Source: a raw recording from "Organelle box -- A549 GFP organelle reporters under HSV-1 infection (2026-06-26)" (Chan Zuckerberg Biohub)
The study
Live human lung adenocarcinoma cells (A549), each well carrying one GFP-tagged organelle marker, are left uninfected or given mCherry-tagged herpes simplex virus 1 (HSV-1) at MOI 3 and imaged by spinning-disk confocal every 3 h. The collection allows organelles to be compared with and without virus.

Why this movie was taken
It is one of 32 infected fields (wells B2, C2) with this marker; 9 uninfected fields are in well A2. It was not chosen for what it shows and may be uneventful. Four panels show one field: top left, GFP-tagged H2BC21 (chromatin marker; maximum projection that may not span the cells' whole depth); top right, label-free phase, one plane; bottom left, the virus's mCherry, which fills infected cells, one plane; bottom right, Hoechst (DNA), one plane. There are 7 frames, at 0, 3, 6, 9, 12, 15 and 18 h after virus was added; 0.352 µm per pixel. Fluorescence is reduced in size, with gamma 0.7 and fixed contrast; the brightest parts can saturate. There is no correction for bleaching, drift or focus. Cells can move, divide or detach unseen between frames.

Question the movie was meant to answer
Do the chromatin marker, DNA stain, cell shape and viral mCherry signal change over 18 h after virus addition, and if so when and in which cells?

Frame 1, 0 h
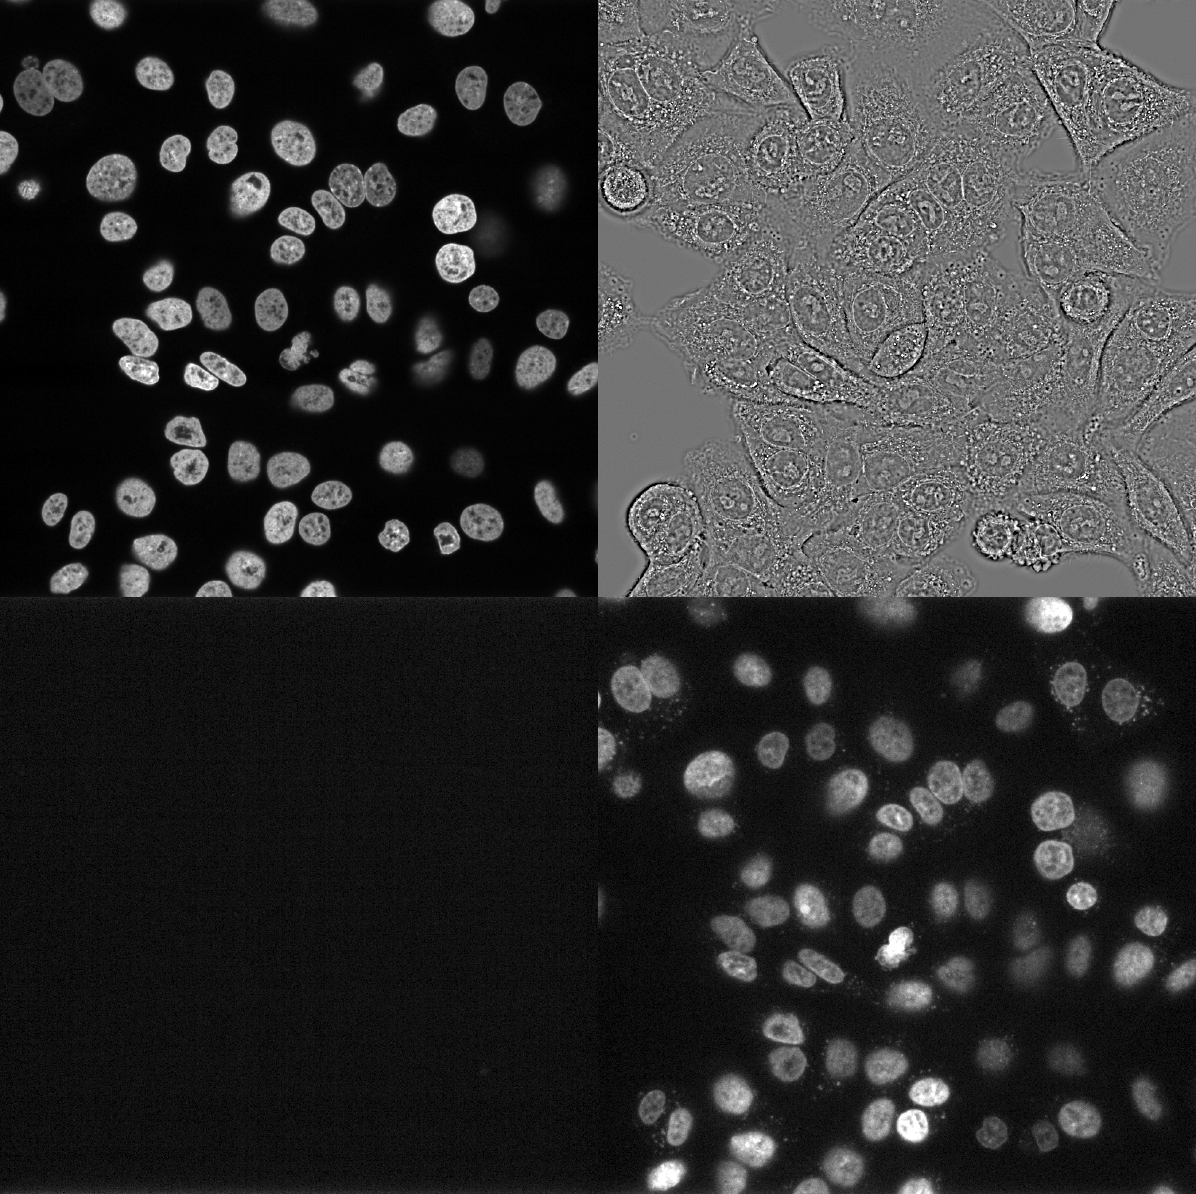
These A549 lung carcinoma cells are at the baseline of infection, before any detectable viral gene expression. Most lie flattened in a patchy epithelial sheet, in interphase: phase shows spread cytoplasm and prominent nucleoli, while H2BC21-GFP, a histone built into nucleosomes, fills oval nuclei with textured chromatin around dark holes that are probably mostly nucleoli. Hoechst binds DNA directly and marks the same nuclei; its puncta outside some of them could be dye held in vesicles or cytoplasmic DNA.

From other work, HSV-1 capsids travel along microtubules to nuclear pores and release their genome into the nucleus. There, viral transcription and DNA replication build compartments that enlarge and press host chromatin toward the nuclear rim. The experiment asks when that takeover shows in histone and DNA patterns, cell shape and mCherry. mCherry is at background throughout the sheet, as expected, since the reporter must first be transcribed, translated and matured; its absence does not mean virus has not attached or entered.

The population is already uneven. H2B and DNA signals differ between nuclei, some cells are rounded, and one compact, lobed, Hoechst-bright nucleus with small fragments beside it is probably dying, or possibly in abnormal mitosis. Rounding or condensation alone therefore cannot be taken as a viral effect later.

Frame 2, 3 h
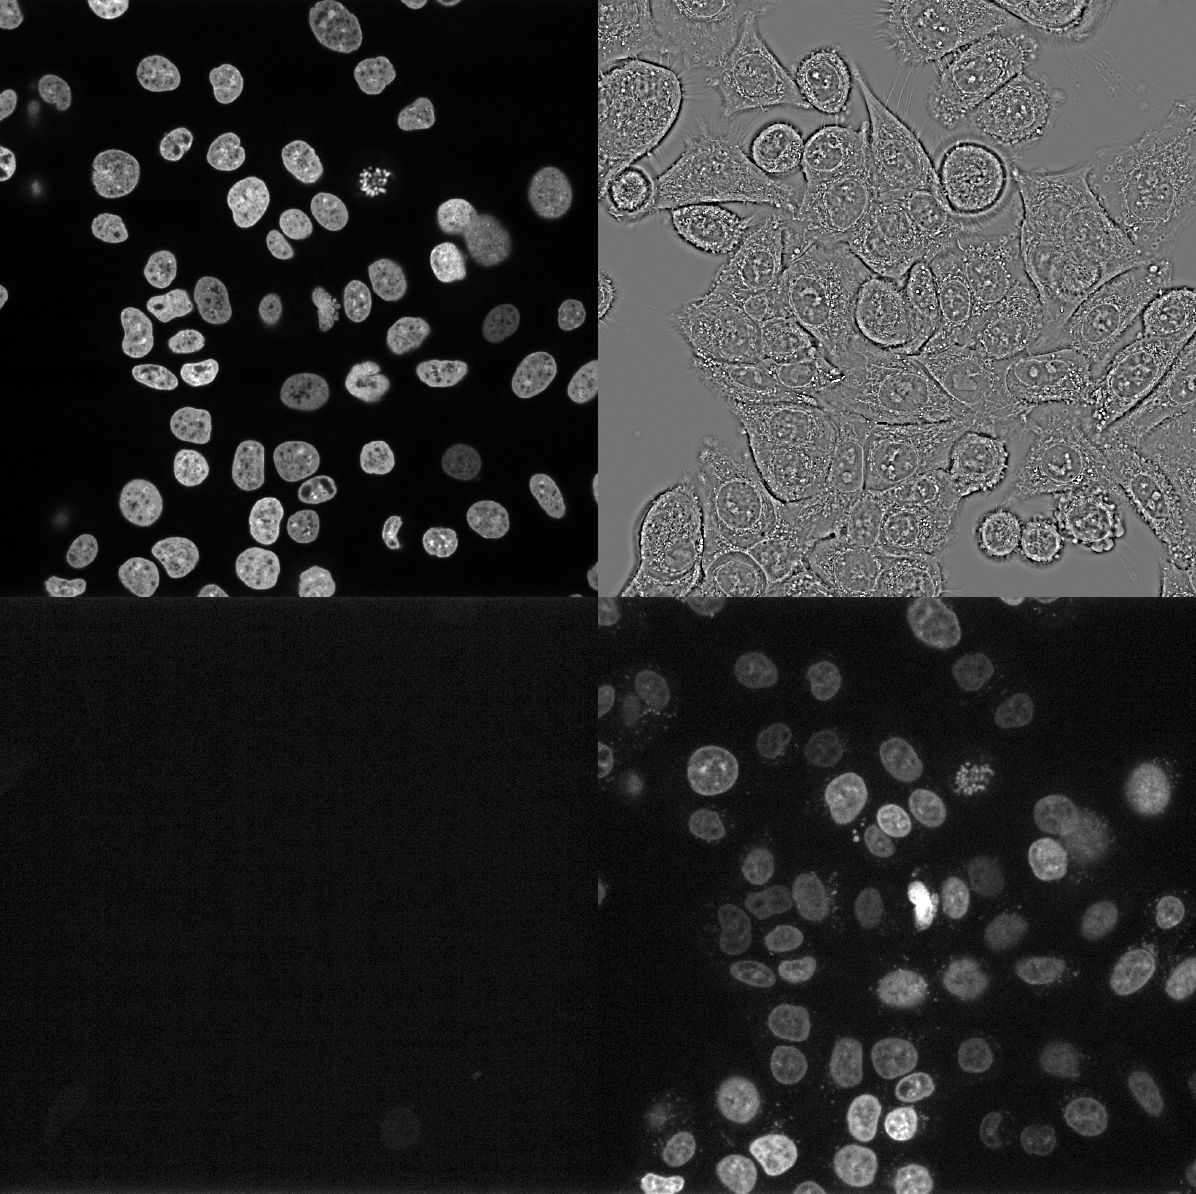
The sheet is loosening while viral reporter output stays near its floor. Phase shows wider gaps, fine fibres at some cell edges and more rounded cells, and cell cover falls from about 89% to 83% of the field. Uninfected fields spread over the same interval, so exposure to virus is a likelier cause than ordinary A549 motility, although a handling difference between wells remains possible.

One rounded cell has entered mitosis: H2B and Hoechst resolve separate condensed chromosomes in a prometaphase-like ring, so this rounding is not a cytopathic effect. The lobed, Hoechst-bright nucleus is still compact and beaded, with no chromosome separation, which favours dying over normal division.

mCherry is barely above background in a few cells. The clearest was already rounded at 0 h, and its nucleus has gone from round to crescent-shaped beside granular cytoplasm. H2B and DNA still fill most of that crescent, so the whole nucleus is deformed rather than its chromatin pushed aside. First reporter expression is likely, but autofluorescence in a stressed cell fits too. Another nucleus now has two large chromatin-poor holes, yet most keep ordinary interphase texture, so no general chromatin margination has begun.

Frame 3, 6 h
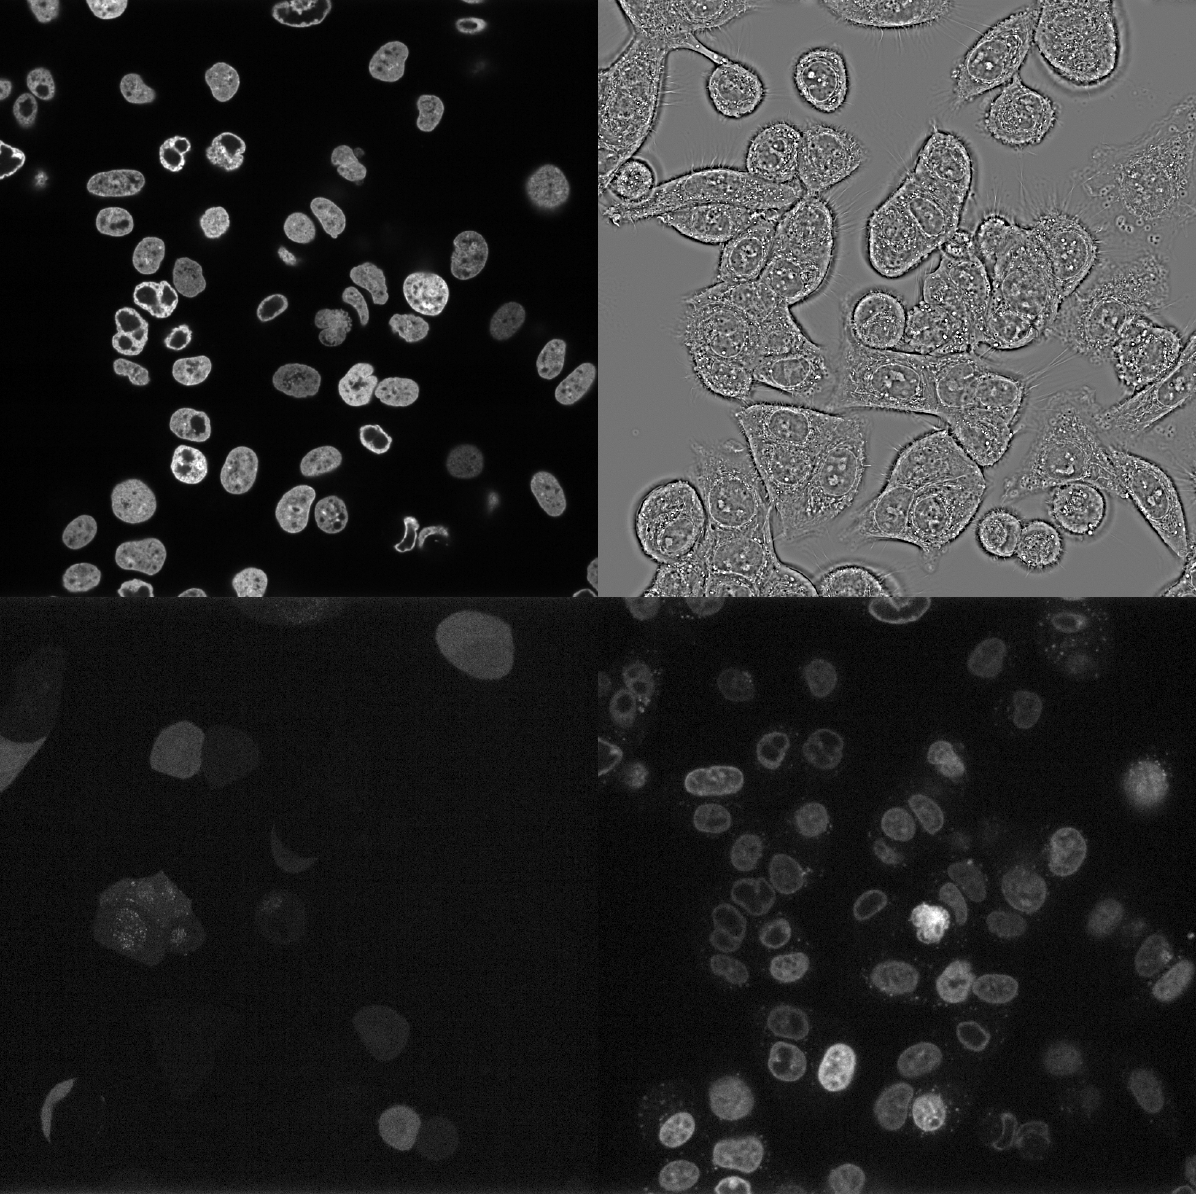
Viral gene expression and nuclear remodelling are now clear, in a minority of the A549 cells. mCherry has risen in several scattered cells and small groups, covering about a quarter of measurable nuclei, and their nuclei are the altered ones: H2B and Hoechst are lost from one or more large rounded areas and confined to rims and strands. Most of these nuclei had ordinary texture at 3 h. Enlarging replication compartments, packed with viral proteins and nucleosome-poor viral DNA, are the likely cause, though no viral protein is labelled here.

In the rounded group suspected at 3 h, mCherry is stronger. The crescent nucleus is now hollow, with a complete chromatin rim, and curves around granular cytoplasm; its neighbour's H2B forms an arc as that cell turns faintly positive. Measurable hollowed nuclei all lie in cells with mCherry above background, the faintest being an adjacent pair, so reporter and chromatin change arise within the same interval.

Cells, including mCherry-negative ones, have pulled into clusters with fine retraction fibres. Uninfected fields keep spreading, so this retraction goes with exposure to virus but does not mark which cells express it. The cell in prometaphase at 3 h has probably left mitosis with one lobed nucleus and small buds, a faulty division. The lobed, Hoechst-bright nucleus has broadened and loosened, without separating chromosomes.

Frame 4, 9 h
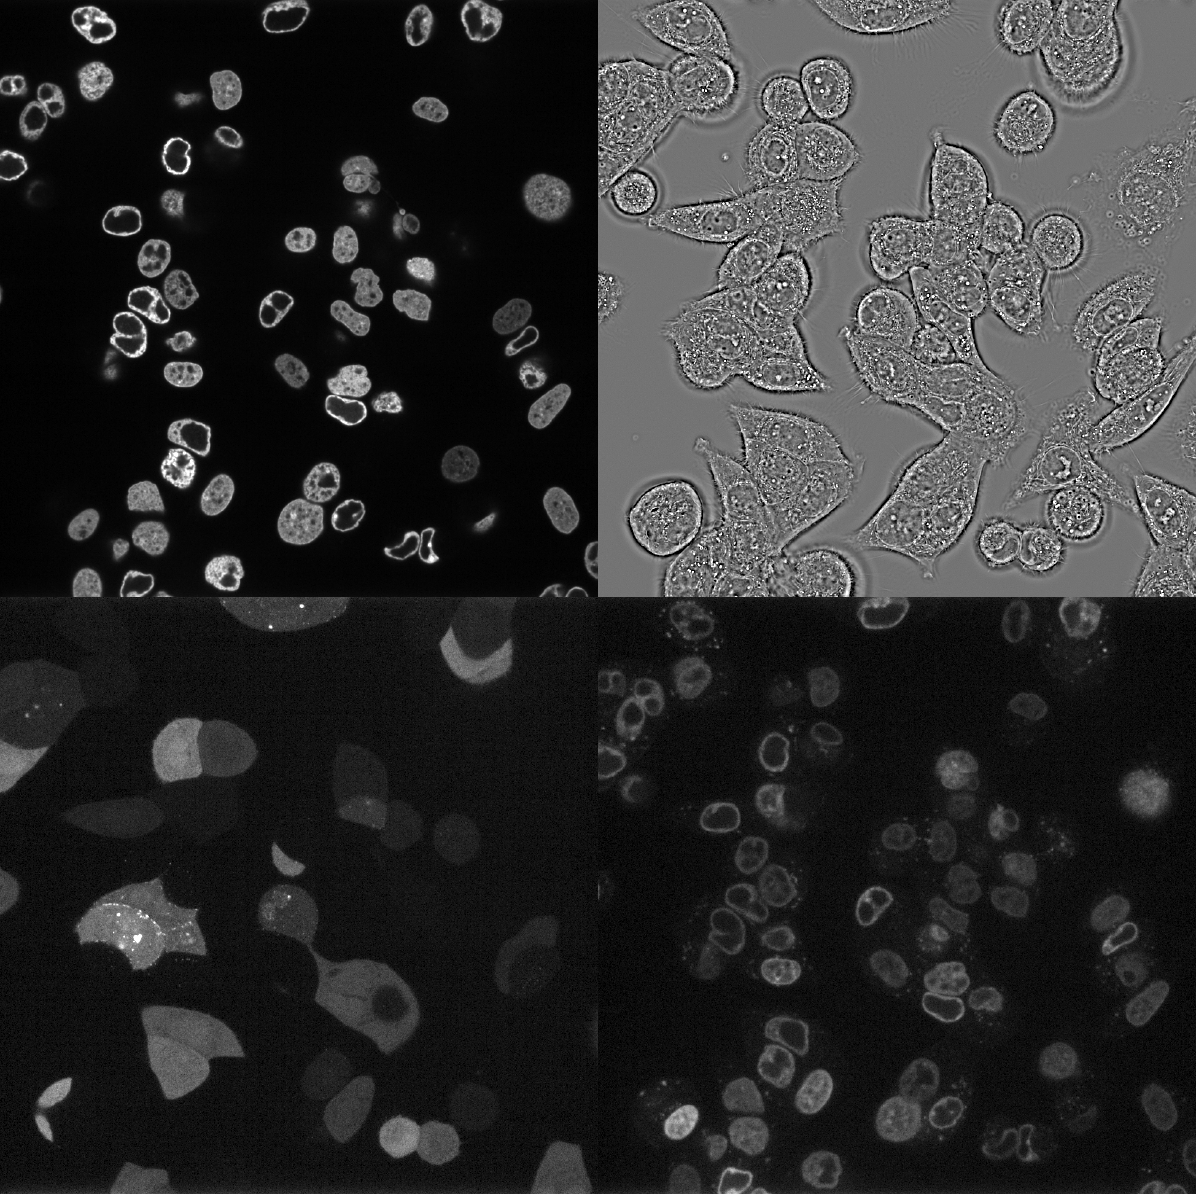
HSV-1 infection is spreading in extent and advancing within individual A549 cells. mCherry now reports viral expression around nearly two thirds of measurable nuclei, against about a quarter at 6 h, and has brightened in most of the earlier positives. In the punctate group, nuclei with several chromatin-poor pockets and thick strands at 6 h are now paired large cavities split by a thin septum. Probably neighbouring replication compartments grew and coalesced, squeezing H2B and DNA into the shared rim.

The adjacent pair with hollowed nuclei and very faint mCherry at 6 h is now strongly positive. One of its nuclei still has a coarse chromatin network, so progression differs between neighbours. Reporter also reaches cells whose nuclei are not yet hollow: only about 40% of measurable nuclei are, so in several cells viral expression is detectable before large chromatin-poor areas form. Many mCherry-negative cells keep ordinary texture; later-starting infections are more likely than secondary spread this early.

More cells are rounded, though many positives remain spread. The lobed nucleus, probably of the cell that was in mitosis at 3 h, now has micronuclei and a thin chromatin bridge to nuclei in a neighbouring cell, a sign of faulty division. Both cells carry faint mCherry, but that does not show that infection caused the fault. The original Hoechst-bright nucleus is gone, apparently leaving only a dim remnant, which favours death.

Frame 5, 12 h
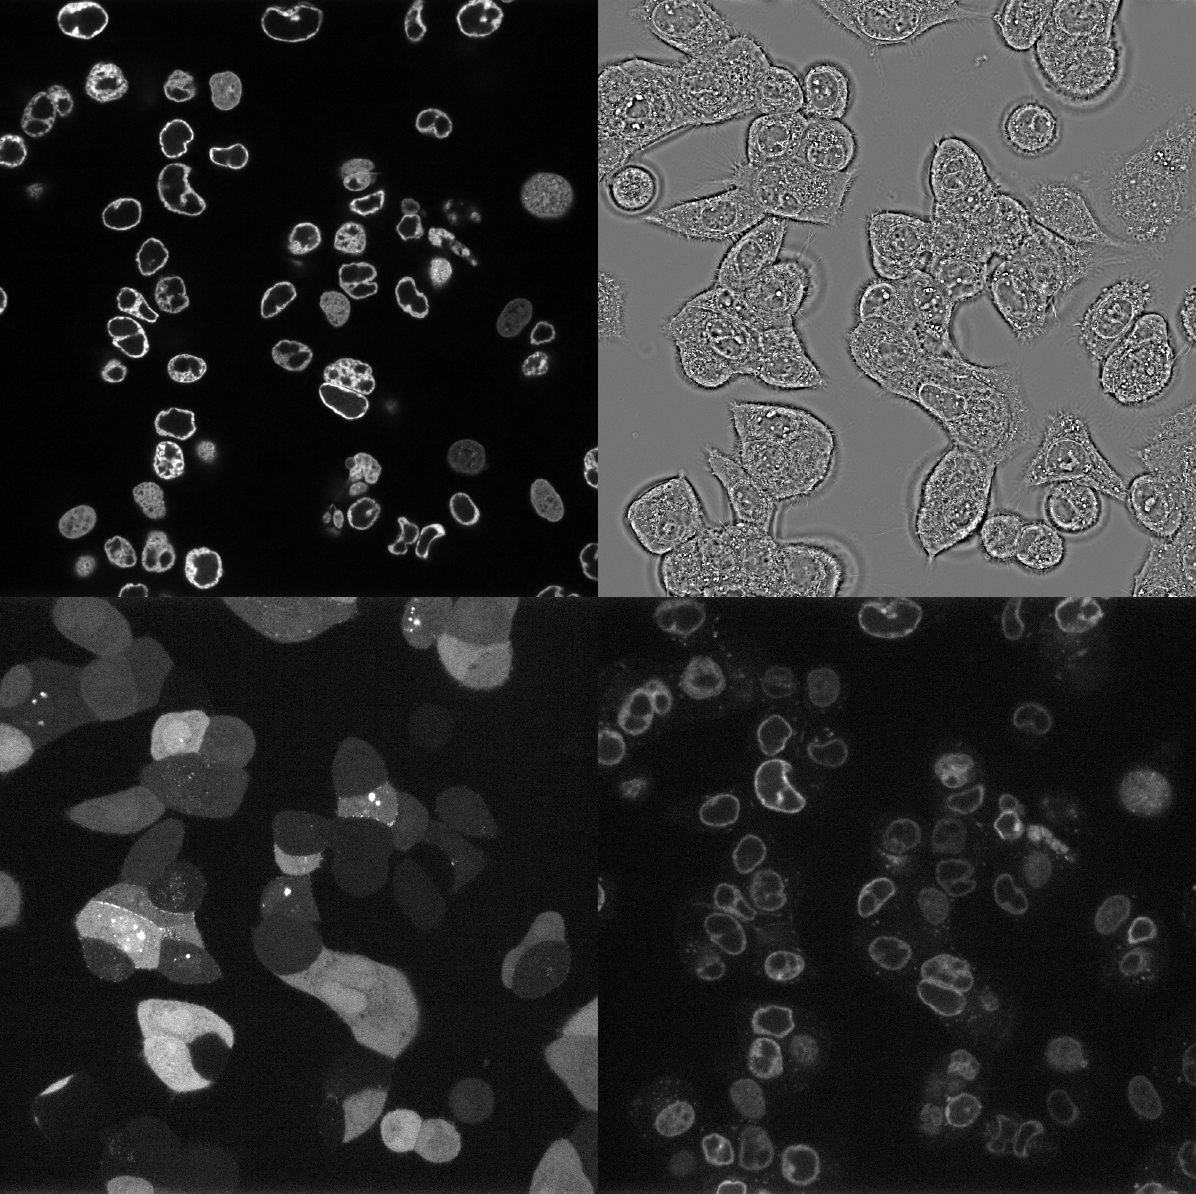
HSV-1 nuclear takeover has now reached most of these A549 cells: about 70% of measurable nuclei have large chromatin-poor areas, up from about 40% at 9 h. The central cluster changes most: several nuclei with ordinary texture and essentially no mCherry at 9 h now confine H2B and Hoechst to rims, septa or pocketed networks, while mCherry has become faint but definite in the same cells. These late starters repeat the earlier sequence, and both signs again appear within one 3 h interval. Slower onset after the original inoculum fits, though cell-to-cell spread is becoming possible.

In several strong expressers, mCherry is now brighter inside the hollow nucleus than in the cytoplasm. Free mCherry can diffuse through nuclear pores, so chromatin-poor space may simply hold more of it; a thicker nuclear region in the optical plane could add to this. Bright mCherry puncta may be vesicles or aggregates.

A few mCherry-negative nuclei remain ordinary, including the large round one. Some rounded cells have apparently flattened, so rounding is not advancing steadily. New clumped H2B- and Hoechst-bright chromatin suggests nuclear fragmentation or faulty mitosis.

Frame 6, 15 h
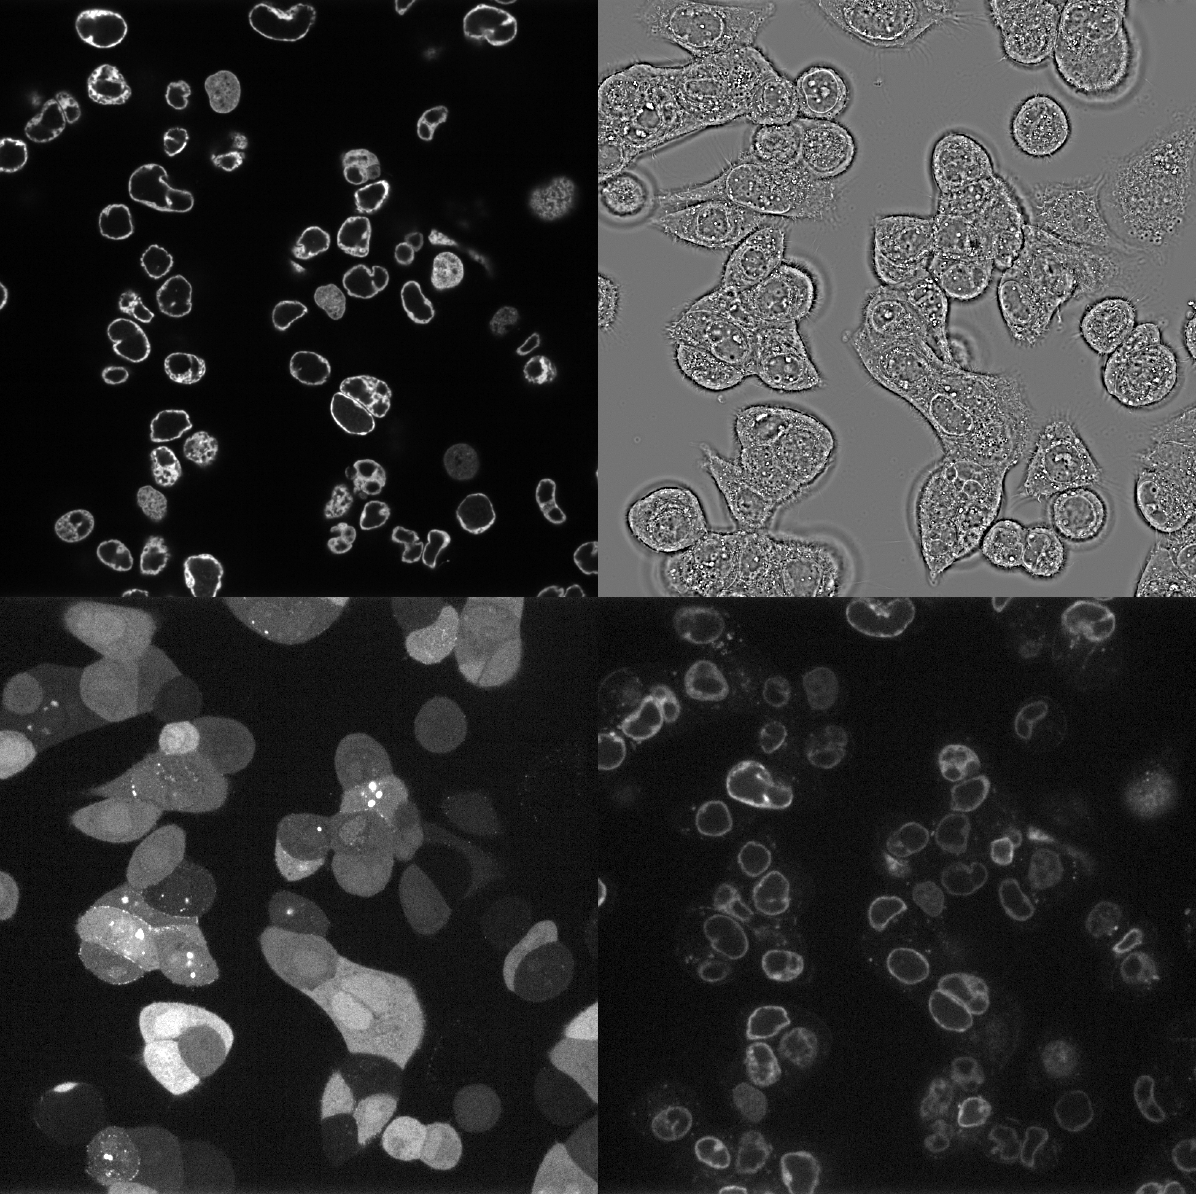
HSV-1 takeover is now filling in among the late-starting A549 cells. In the central cluster, nuclei that were hollow or pocketed with only faint mCherry at 12 h now sit in clearly mCherry-positive cells, so reporter keeps accumulating after chromatin has been displaced. Several pocketed nuclei have become single cavities with H2B and Hoechst in thin rims, consistent with compartments continuing to merge.

The dark cell wedged between the brightest expressers has turned clearly positive as its fine-textured nucleus became a coarse chromatin network. Near the edge of the sheet, a spread cell has rounded up and shows weak mCherry while its nucleus is only finely mottled, so there reporter and rounding are visible before hollowing. Spread from neighbours is possible by now, but slow first infections fit equally well.

Late damage is emerging: one strong expresser has contracted from polygonal to small and round, with a shrunken nucleus, and another nucleus has collapsed into clumps. Other positives stay spread, so cytopathic rounding is uneven. The large round nucleus, in a cell still without diffuse mCherry, is now mottled and notched, perhaps early remodelling, though focus could contribute; the first fine mCherry puncta dot that cell's edge. A few other nuclei still look ordinary.

